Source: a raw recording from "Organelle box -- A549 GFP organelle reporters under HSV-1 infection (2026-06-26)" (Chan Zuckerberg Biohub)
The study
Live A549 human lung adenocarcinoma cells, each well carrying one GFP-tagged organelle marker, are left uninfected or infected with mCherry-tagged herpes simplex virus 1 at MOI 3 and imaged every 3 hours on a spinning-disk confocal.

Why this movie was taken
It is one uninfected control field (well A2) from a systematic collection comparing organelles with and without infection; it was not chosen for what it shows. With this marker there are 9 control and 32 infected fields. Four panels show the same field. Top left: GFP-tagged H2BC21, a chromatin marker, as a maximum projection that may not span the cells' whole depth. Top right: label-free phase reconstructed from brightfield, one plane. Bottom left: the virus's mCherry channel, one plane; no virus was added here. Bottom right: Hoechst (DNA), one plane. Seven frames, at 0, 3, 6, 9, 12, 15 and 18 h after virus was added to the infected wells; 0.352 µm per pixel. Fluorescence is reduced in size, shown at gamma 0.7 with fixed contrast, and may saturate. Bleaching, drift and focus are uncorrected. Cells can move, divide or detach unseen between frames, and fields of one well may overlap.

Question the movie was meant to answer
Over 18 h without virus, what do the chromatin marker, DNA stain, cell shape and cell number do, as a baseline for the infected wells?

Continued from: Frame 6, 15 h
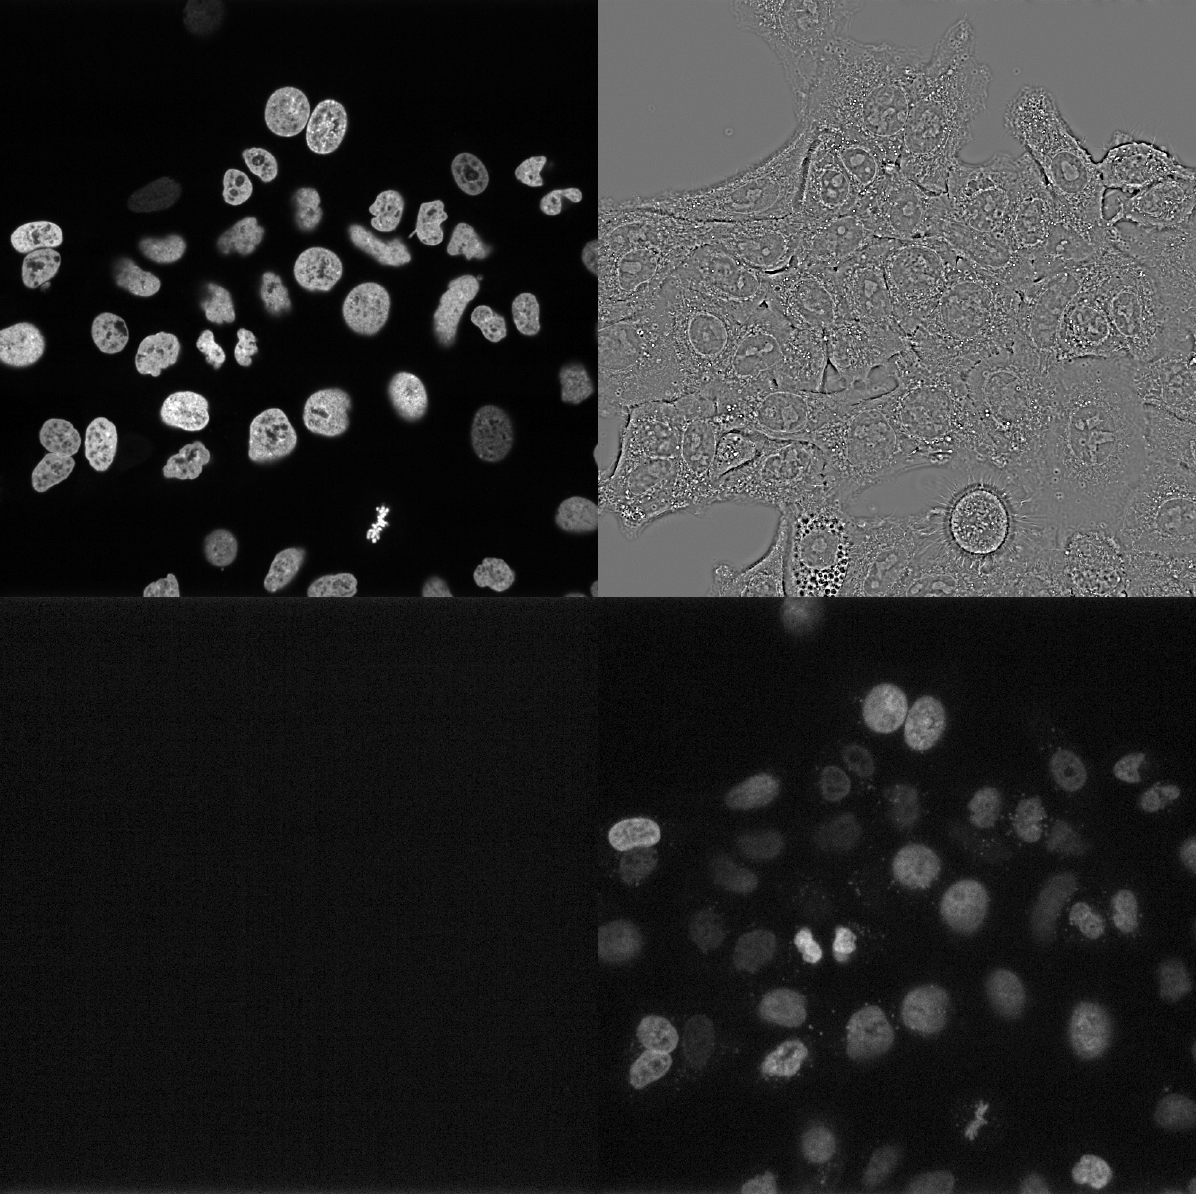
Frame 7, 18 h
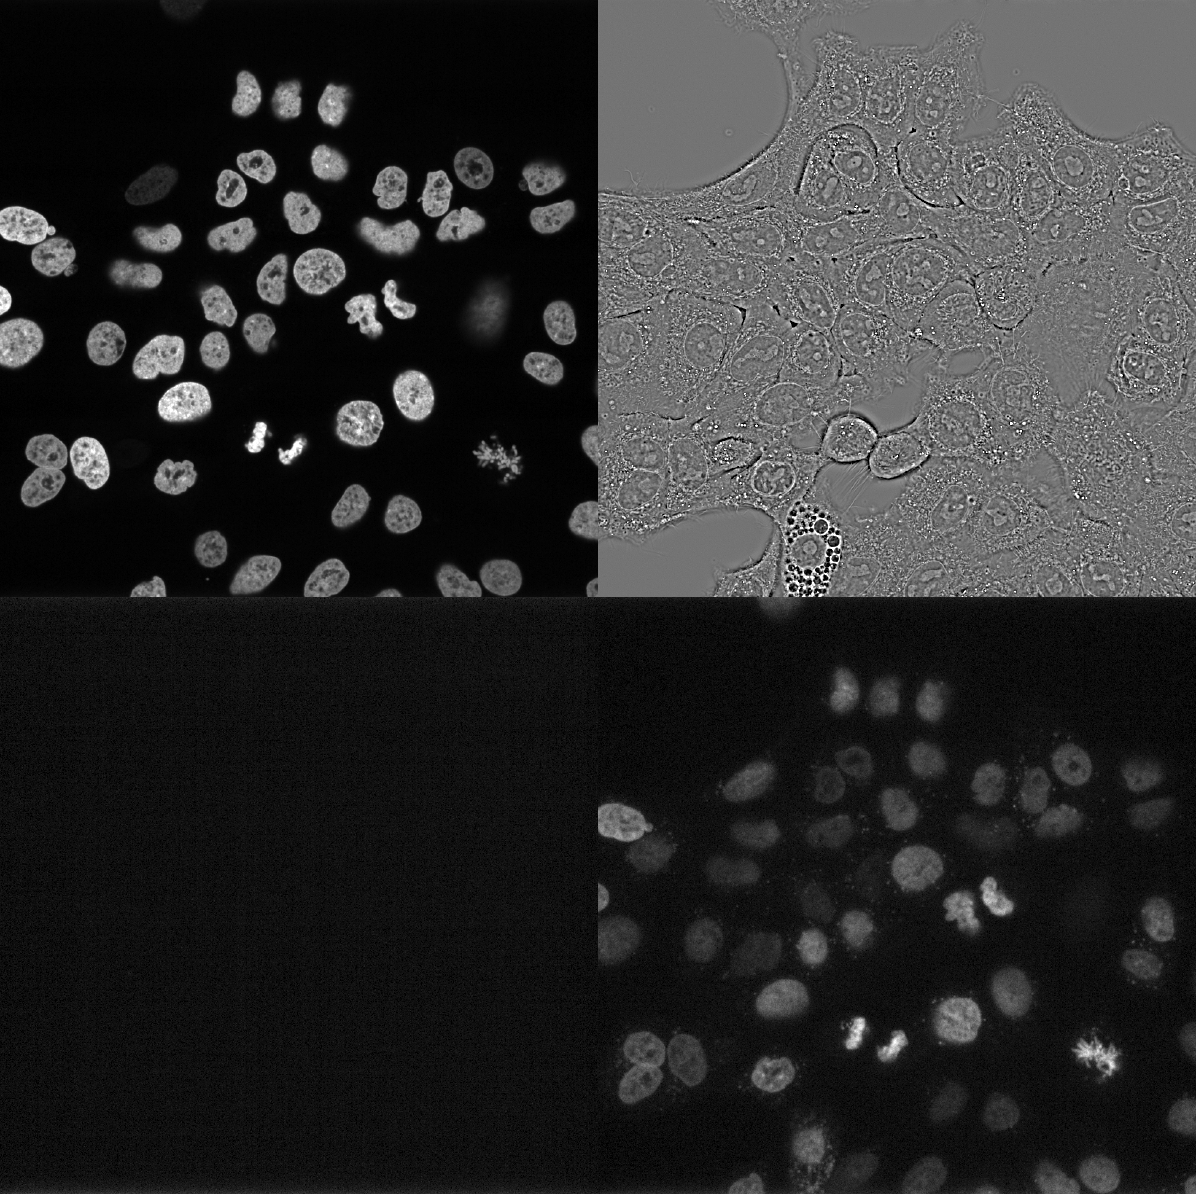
The uninfected cells are still dividing at 18 h, so the baseline is continued proliferation. Both large nuclei at the island's top edge have given way to what are probably four small daughters. The metaphase cell has evidently divided into two flat interphase cells, and the earlier telophase masses have decondensed into small nuclei.

Newer divisions are at successive stages. In the right centre, a large nucleus has become two lobed, still-compact masses, probably in late telophase. Near the lower edge, another has become two condensed masses in paired round cells finishing cytokinesis, beside a gap. Their neighbour's chromatin has coarsened, perhaps in prophase.

The weak-H2B, Hoechst-bright nucleus has resolved into scattered chromosomes in a still-flat cell, fitting prometaphase, so low H2B label did not prevent mitotic entry.

The vesicle-filled cell's vacuoles have enlarged around an intact nucleus. Two left-edge nuclei carry small buds or micronuclei, so nuclear irregularity also occurs without virus. mCherry stays empty.

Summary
These uninfected A549 cells cycle asynchronously, packing chromatin tightly for mitosis and reopening it in interphase. H2B follows that cycle throughout; Hoechst shows the same chromosomes, but its brightness differs greatly between cells. A rounded cell was probably in metaphase at 0 h. The clearest division runs from one interphase nucleus at 0 h, through condensed sister masses at 3 h, to two reopened daughter nuclei at 6 h, which persist undivided to 18 h. Paired nuclei imply further divisions by 6, 9 and 12 h, although crawling makes some parentage tentative.

Prometaphase was caught at 12 h, and a metaphase-like bar and telophase masses at 15 h. At 18 h two sister pairs were finishing division while another cell was probably in prometaphase. Several dividing cells rounded up, held by retraction fibres, and then flattened; the 15 h telophase pair and the 18 h prometaphase cell were flat.

Meanwhile the cells spread and migrated, and open area fell from roughly 40% to under 20% of the field. One cell without a labelled nucleus crawled in by 6 h, rounded by 9 h and was gone from its place by 15 h, so some loss by detachment is possible.

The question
Without virus, interphase chromatin keeps its mesh and nucleolar gaps, interrupted by mitotic condensation. Hoechst marks the same nuclei and condensed chromosomes, but typical nuclear staining falls about threefold over 18 h and becomes uneven, while H2B dims only by about a sixth. Most cells stay spread, with many rounding transiently to divide. Visible nuclei rise from roughly 33 to 57, through division plus an unknown contribution from cells crossing the field edges.

The movie answers this clearly for this field. Three other fields of the same well behave alike: nuclei increase about 1.4- to 1.7-fold and Hoechst falls about threefold, though these fields may overlap and are one well. The 0, 3 and 6 h frames show a complete division; 12, 15 and 18 h show continued cycling. Rounding, lobed nuclei, vacuoles or dim Hoechst alone therefore cannot indicate infection. Chromatin rims around emptied nuclei, seen in an infected field by 9 h with widespread rounding, do not appear here.

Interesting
1. Hoechst dims unequally despite strong H2B, as in the daughters at 6 h. Division is not required: two right-cluster nuclei fell to about a third of their Hoechst between 3 and 9 h without dividing, while neighbours kept roughly two-thirds or more. Dye export is one candidate: a small fraction of A549 cells is Hoechst-dim unless treated with verapamil, and is enriched in ABCG2 (PMC6000669, PMC2234429). Dilution, focus and bleaching also matter, so confidence in the cause is low to moderate. Z-stacks with an ABCG2 inhibitor, and restaining after fixation, would test this.

2. Daughter nuclei often stay lobed, one carried a chromatin tail at 15 h, and a left-edge nucleus had a bud from 9 to 18 h. This may reflect segregation errors, inherent to this line or aggravated by dye and light; the related dye SiR-Hoechst with light causes anaphase bridges in other human lines (PMC10509460). The shapes are clear, the cause is not. Frequent imaging with lamin and centromere markers, with and without Hoechst or illumination, would separate these.

3. One vesicle-rich cell below the island spread by 6 h, gathered small droplets by 12 h, then filled with large vacuoles at 15–18 h without dividing. Lipid storage, swollen endolysosomes or stress could explain it. I am fairly sure of the change, not of its cause. Neutral-lipid, LAMP1 and viability dyes would distinguish these.

